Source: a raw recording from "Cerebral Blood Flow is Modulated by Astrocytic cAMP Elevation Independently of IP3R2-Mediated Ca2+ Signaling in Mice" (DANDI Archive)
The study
Astrocytes wrap the brain's blood vessels. The authors ask whether raising astrocytic cAMP, using the blue-light-activated enzyme bPAC, changes vessel diameter, and whether this needs calcium release through IP3R2. Startle and whisker stimulation, control mice and IP3R2 knockouts serve as comparisons.

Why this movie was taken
It is one of several control-group recordings with 2 min of whisker stimulation. The mouse is a 12-week-old female C57BL/6J under ketamine-xylazine; no blue-light pulse is listed. Somatosensory cortex is viewed from above with a one-photon macroscope. Albumin-mScarlet labels plasma, so surface vessels are bright. Left: fluorescence. Right: smoothed change from the first 20 s (mid-grey none, white brighter, black dimmer; -5% to +5%). Bright lines along both walls mean widening, dark lines narrowing; one bright and one dark wall means movement. The clip runs 0 to 318 s, about 2 s per frame, each averaging 10 raw frames, so fast changes are blurred. Stimulus start is not stored. Small sideways shifts were corrected and broad brightness changes divided out; slow, even vessel brightening can come from background bleaching. Scale is not recorded, and the picture may be rotated or mirrored.

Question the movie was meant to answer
Do surface vessels change diameter during a recording with prolonged whisker stimulation and, if so, which ones, when and in what direction?

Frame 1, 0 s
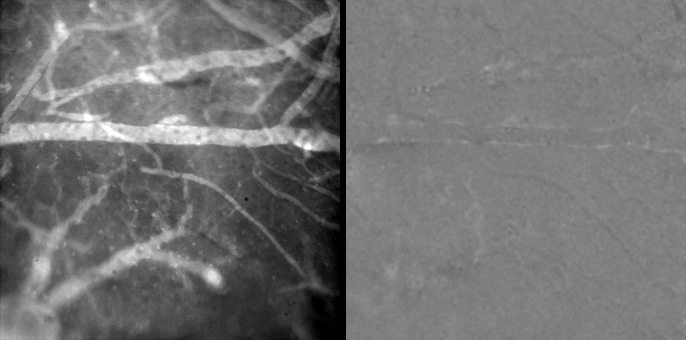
The brain's surface vessels feed and drain the somatosensory cortex. Pial arteries, wrapped in contractile smooth muscle, set inflow through their calibre and send branches down into the tissue; thinner-walled veins collect the blood and change width more passively. Below the surface, astrocyte endfeet sheathe the vessels. In other work, whisker input excites barrel cortex, and neurons, interneurons and probably astrocytes release signals that relax smooth muscle, with dilation spreading upstream through the endothelium. This control recording asks whether, and where, prolonged whisker input alters calibre without optogenetic cAMP elevation.

Albumin-mScarlet fills the plasma, so the frame maps lumens, not muscle or astrocytes. A broad trunk crosses the field, with a branch joining its upper side, while wide, blurred vessels converge on a large trunk at the lower corner, a pattern suggesting veins. Artery or vein identity is otherwise uncertain from shape alone.

The network is near baseline. The central trunk is already slightly wider than its own 20 s average, since both walls carry faint bright lines; the stronger lower line suggests some displacement too. With stimulus timing unknown, this is probably spontaneous vasomotion, the slow rhythmic tone of arterial muscle, rather than an evoked response. Most other vessels show little difference.

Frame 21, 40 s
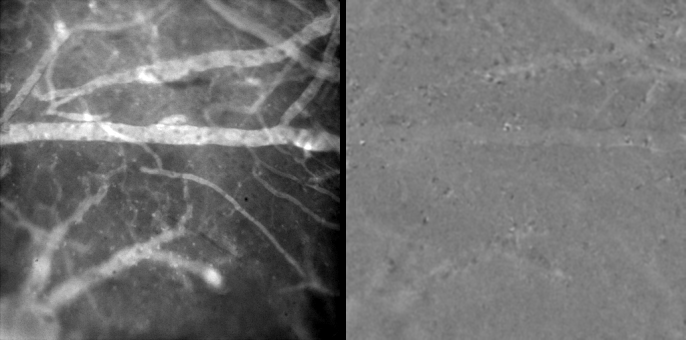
The central trunk keeps fluctuating around its resting calibre rather than settling into a new one. Its width dips near 10 s, rises about 2% at 12 s, dips again near 18 s, then widens most at 22 s, by 3-4% toward its branched end but only about 1% at the other, with paired bright wall lines and a brightened joining branch. A smaller swing of 1-2% runs along the trunk at 34 s and has reversed by 38 s. Swings that recur about every 10-12 s and reverse within one or two frames fit vasomotion, in which calcium in coupled smooth-muscle cells probably rises and falls together. This makes the trunk more likely an artery. Nothing is sustained, so none of these swings looks like a response to prolonged whisker input.

A thin vessel running into a vein-like branch brightens near 26 s, as does its junction, then fades. Because red cells exclude the plasma label, this may be a passing plasma-rich stretch of blood rather than dilation. The faint, even brightening left in several lumens at 40 s, without wall lines, probably reflects background bleaching.

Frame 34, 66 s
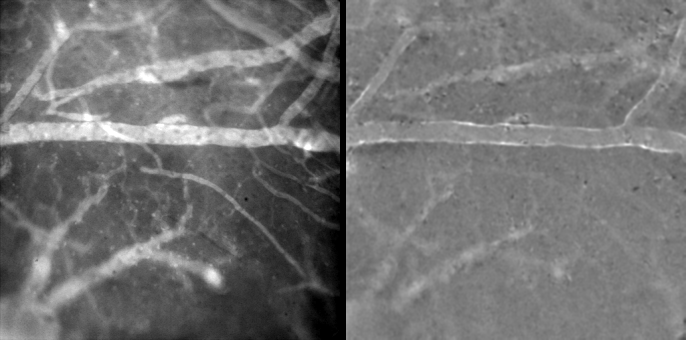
The arterial side of the network dilates together and abruptly. The central trunk sits 1-2% narrow around 44-52 s and is still slightly narrow at 64 s; one frame later, at 66 s, it is about 3-4% wider than at rest, with both walls bright along nearly its whole length. The joining branch brightens mainly along one wall, and the slanting vessel at the trunk's other end widens by about 6%. The change therefore takes about 2 s or less.

This is more widely shared than the earlier swings, which left the slanting vessel unchanged. Smooth muscle has probably relaxed as its calcium fell, with hyperpolarization spreading through coupled endothelium. The stimulus time is not stored, but in two other control recordings made with the same protocol arteries also widen abruptly at about this moment, so this is probably the onset of the whisker response rather than a chance swing. A slight tissue movement at the same instant is much too small to account for it.

The vein-like vessels and the oblique upper trunk brighten mainly within their lumens, without widening, so altered plasma content, flow or bleaching correction is likelier. The shared dilation strengthens the case that the central trunk and slanting vessel are arterial.

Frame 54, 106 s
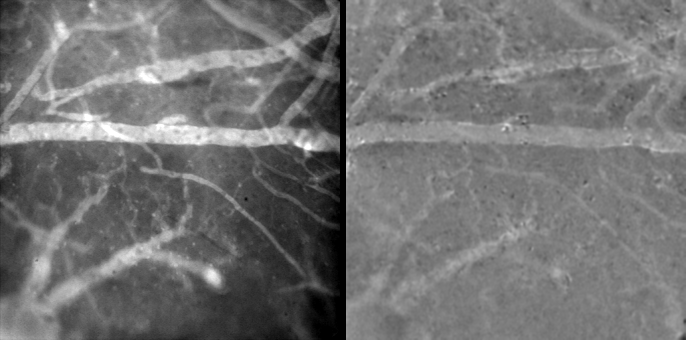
The arterial response splits: the trunk gives up most of its first dilation, but the slanting vessel at its far end stays wide. By 70 s the trunk's paired wall lines have faded and the stretch near the joining branch is about 2% narrower than at rest, a rebound as smooth muscle regains tone. That stretch then widens again by about 3% at 78-84 s, and afterward the trunk holds only about 1% above rest. The slanting vessel falls from its 66 s peak to about 1% at 70 s, then climbs back and averages about 3.5% wide through 106 s; the vessel continuing from its outer end widens by a similar amount. Maintained dilation in these smaller arteries fits continuing whisker input. In awake mice, penetrating arterioles likewise dilate quickly and then widen progressively while whisker stimulation lasts, the late part depending partly on astrocyte calcium (PMC9780254); which cells act here is not shown.

The oblique upper trunk changes later and more slowly: from about 85-92 s its broader part gains a line along both edges and widens by about 2%. Lagging the arteries by some 20 s, this may be passive venous filling, though focus drift could contribute. Even brightening inside many other vessels fits background bleaching better than dilation.

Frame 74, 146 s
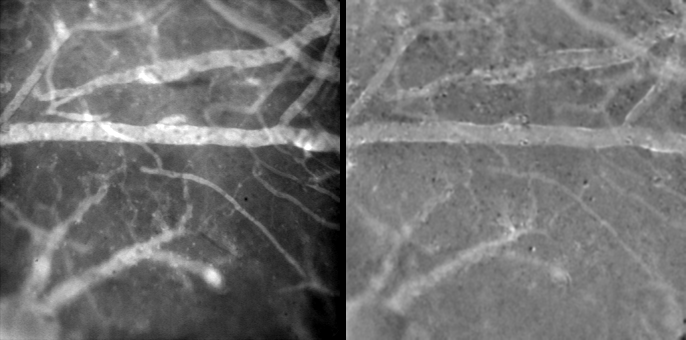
The arteries stay moderately dilated and their widening slowly builds. The slanting vessel rises from about 3.5% to about 5% above rest and stays there at 146 s. The central trunk is also held above its resting width, by 1-2% over much of its length and by about 3% near the joining branch, with small faster swings on top, the clearest at 122 s and 138-140 s. Smooth muscle is therefore probably kept partly relaxed while vasomotion continues around this raised level, as expected if whisker input is still driving the tissue. A slow climb also fits the anaesthetic: spontaneously breathing mice under ketamine-xylazine are hypercapnic and show small, sluggish vascular responses to paw stimulation (PMC7317444). The branch joining the trunk's upper side gains a sharp line on one wall at 140 s that outlasts the trunk's peak; without a clear partner, displacement contributes.

The oblique upper trunk also keeps widening in its broader part, reaching about 3-4% with a line along both edges. Slow passive venous filling downstream of dilated arteries is plausible, though focus drift could mimic it. The lower vein-like vessels brighten within their lumens, most sharply at one tributary junction, without widening.

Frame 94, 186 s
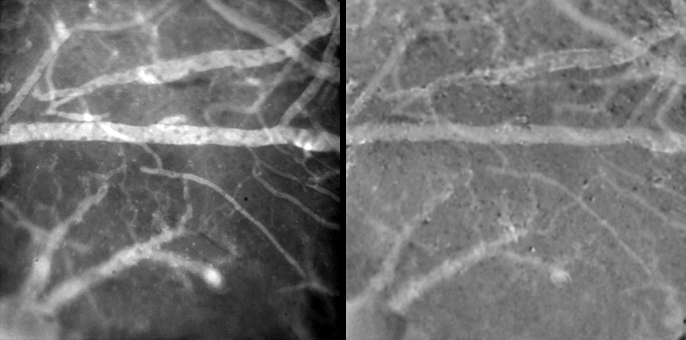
The arterial side makes its largest swing so far, then loses its prolonged dilation within one frame. At 152 s the trunk briefly narrows about 1% below rest, both walls darkening, and the slanting vessel drops from 5% wide to 2%. At 154-156 s all of them rebound: the trunk is 3-4% wide along most of its length and nearly 7% near the joining branch, and the slanting vessel is over 6% wide. A brief constriction followed by overshoot suggests that coupled smooth muscle contracted and relaxed together. Smaller peaks follow at 164-166, 172 and 178-180 s, while the slanting vessel holds at about 5-7%.

Between 184 and 186 s the slanting vessel falls from 6% to 2% and the trunk returns to rest. The maintained arterial dilation thus began at 66 s and ended at 186 s, matching a two-minute stimulus, and in two other control mice arteries also narrow at 186-188 s. Whisker input therefore probably stopped at about this time, letting smooth muscle regain tone.

The oblique upper trunk does not follow: it keeps its edge lines and stays about 3% wide at 152 and 186 s, as a slowly emptying vein might, or from focus drift. The lower vein-like vessels show no widening.

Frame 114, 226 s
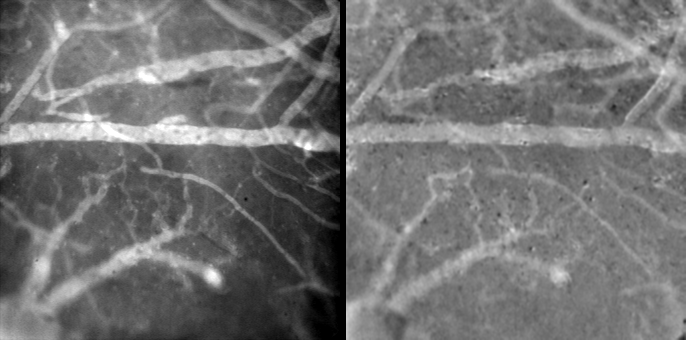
The arteries contract below their recent level and then resume brief, strong swings. At 188-200 s the trunk lies about 1% below rest over much of its length and the slanting vessel dips nearly 3% before recovering. Arteries in spontaneously breathing ketamine-xylazine mice also undershoot after paw stimulation (PMC7317444), so smooth-muscle tone has probably rebounded after whisker input ended. Swings return at 204 s, mainly near the branched end, and at 218 s: for a single frame both walls of the whole trunk brighten, it widens about 4% and over 6% near the joining branch, and the slanting vessel and branch join in. By 220 s most is gone, and a weaker swing follows at 224 s. This dilation is as large as the 66 s onset, so arteries can relax this strongly without an apparent stimulus.

The thin, looping vessel entering the lower vein-like tributary brightens from about 200 s, and by 212-226 s a narrow bright stream continues along the tributary. This is probably plasma-rich blood, with fewer label-excluding red cells, flowing in before it mixes; slight widening is possible, but its walls are not resolved.

The oblique upper trunk is still 2-4% wide, but starts to shrink as its edge lines fade, fitting slow venous emptying or drifting focus.

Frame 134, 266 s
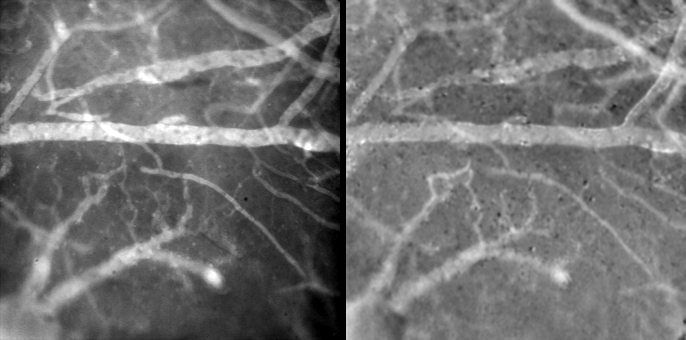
The arterial side keeps making brief swings around a level close to rest. At 230 s the trunk widens by 2-3% along its length and the slanting vessel by about 5%; both fall back to near or below rest at 240-246 s, widen again at 248-252 s, weaken at 260 s, and at 266 s the widening is mostly local, about 3% near the joining branch. Smooth muscle probably relaxes and recontracts together along the network during the larger swings and more locally in the smaller ones. The joining branch follows in time, but both its edges shift the same way at 250 s, so part of its single bright wall is displacement by the moving trunk. Each swing ends within a few seconds, unlike the earlier two-minute dilation.

The thin looping vessel stays bright, and from about 240-246 s a second fine vessel from the same loop stands out down to the neighbouring vein. A shared source probably now delivers plasma-rich blood to both, as red cells distribute unevenly at the branch point, though slight widening is possible. The blurred vessel crossing near the branch brightens throughout its lumen by 266 s, without clear paired walls. The oblique upper trunk returns close to its starting width over much of its length.

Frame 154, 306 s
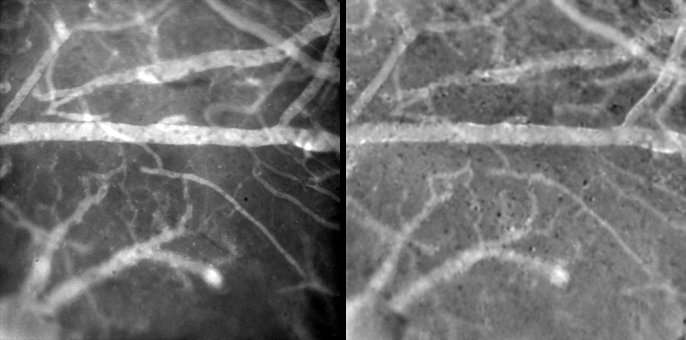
The plasma-rich supply to the small looping vessel shifts between its two outlets and then wanes. The second fine vessel is brightest at 272 s, down to its junction with the neighbouring vein, but fades by 280 s as the loop's path into the first tributary peaks at about 278-284 s. Both then dim unevenly, and by 306 s the loop has lost nearly half of its peak signal. Red cells probably partition differently at the shared branch point from moment to moment, then re-enter both paths; small calibre changes remain possible. The episode is slow and reversible.

The central artery-like trunk continues its low-amplitude vasomotion, mostly within 1-2% of rest. It narrows slightly around 276-284 s, recovers by 290-300 s, and makes a brief narrowing at 304 s, when the joining branch also loses its wall line; by 306 s both have recovered. Smooth muscle probably contracted briefly along the network. At 306 s the trunk's upper wall is bright near its branched end, with only a fine, partial line opposite, so displacement contributes. The vein-like vessels show no clear paired-wall widening.

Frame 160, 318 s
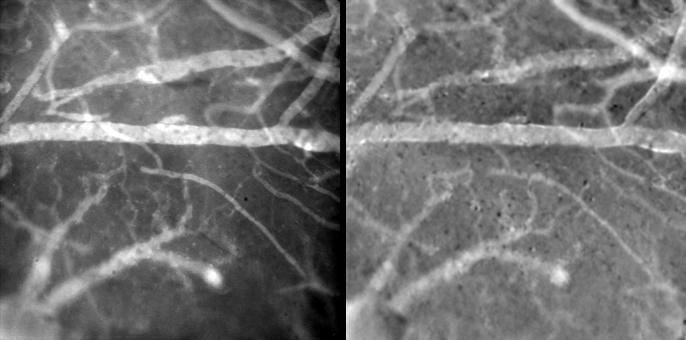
Blood is probably rerouted through the small vessels beside the artery's joining branch. At 306-308 s, the fine vessel running alongside that branch carries a bright plasma signal. By 310 s this has faded, while the forked vessel on the branch's other side brightens along with a thin limb crossing the trunk and fine vessels beyond it. The new pattern persists to 318 s. Both routes meet the blurred vessel crossing near the branch, which also brightens, so plasma-rich and red-cell-rich blood probably exchanged paths there. Filling without resolved wall lines within about 2 s fits red-cell redistribution better than dilation, though small calibre changes could have steered it.

The artery-like trunk makes one more small swing: its calibre is at or slightly below rest around 310-314 s, then at 316-318 s it widens by about 2% toward both ends, with little change between, as the joining branch's edge sharpens. This supports slight local widening, probably through smooth-muscle relaxation. The swing is small and shows no return of a maintained dilation. The lower vein-like vessels show no proven widening.

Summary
Pial arteries set cortical inflow through smooth-muscle tone, veins drain the tissue more passively, and plasma albumin outlines both lumens. The central trunk and the slanting vessel at its far end behave like arteries. At first the trunk only swings around rest, by up to 4% at 22 s. At 66 s trunk and slanting vessel widen together within about 2 s. The trunk soon gives up most of this, but the slanting vessel re-widens, climbs from about 3% to 5-6% and stays wide until 184 s; the trunk holds a smaller gain of 1-3%. At 186 s both fall back, with a slight undershoot at 188-200 s. Brief network-wide swings ride on this, the largest at 154-156 s (up to 7% near the joining branch) and 218 s (up to 6%), and continue at lower amplitude to the end. Smooth-muscle calcium probably fell and rose together across coupled cells. The oblique upper trunk widens slowly by 3-4% from about 85 s and shrinks after about 200 s. Lower vein-like vessels brighten without widening. Small vessels brighten selectively, around a loop at about 200-306 s and beside the joining branch from 310 s, probably because plasma-rich blood was redistributed.

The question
Yes: surface vessels change calibre, and the clearest prolonged change is arterial dilation from 66 to 186 s, strongest in the slanting vessel and weaker in the trunk. Stimulus onset is not stored, but the 120 s duration matches the stimulus, and arteries in other control mice widen at about 66-70 s and narrow at about 186-188 s, so whisker input probably ran from just before 66 s to about 185 s. Brief swings in both directions occur before, during and after, so single peaks such as 154 and 218 s cannot be assigned to it. The oblique upper trunk may be a vein filling late and emptying slowly, though focus drift is not excluded. No lower vein widens convincingly.

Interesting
First, the slanting vessel holds its dilation while the larger trunk mostly relaxes back. Smaller arteries may be closer to the active tissue, or the trunk may receive only part of a dilation conducted from them. In awake mice the late part of sustained arteriole dilation depends partly on astrocyte calcium (PMC9780254), which this movie does not report. Confidence in the dilation is high, in the explanation low; repeated trials with stored onset and astrocyte and smooth-muscle calcium imaging would test it.

Second, large arterial swings occur at 154-156 and 218 s, one during and one after the probable stimulus. They may be vasomotion or systemic changes in blood pressure or breathing. Confidence that they are real is high, because both walls of the trunk and a side artery move together; pressure and breathing records would separate the causes.

Third, fine vessels around the loop brighten and fade over tens of seconds, and routes beside the joining branch switch within about 2 s near 310 s. Red cells and plasma probably partition unevenly at branch points, perhaps steered by small calibre changes or transient plugging. Confidence is moderate; faster imaging with labelled red cells would test it.

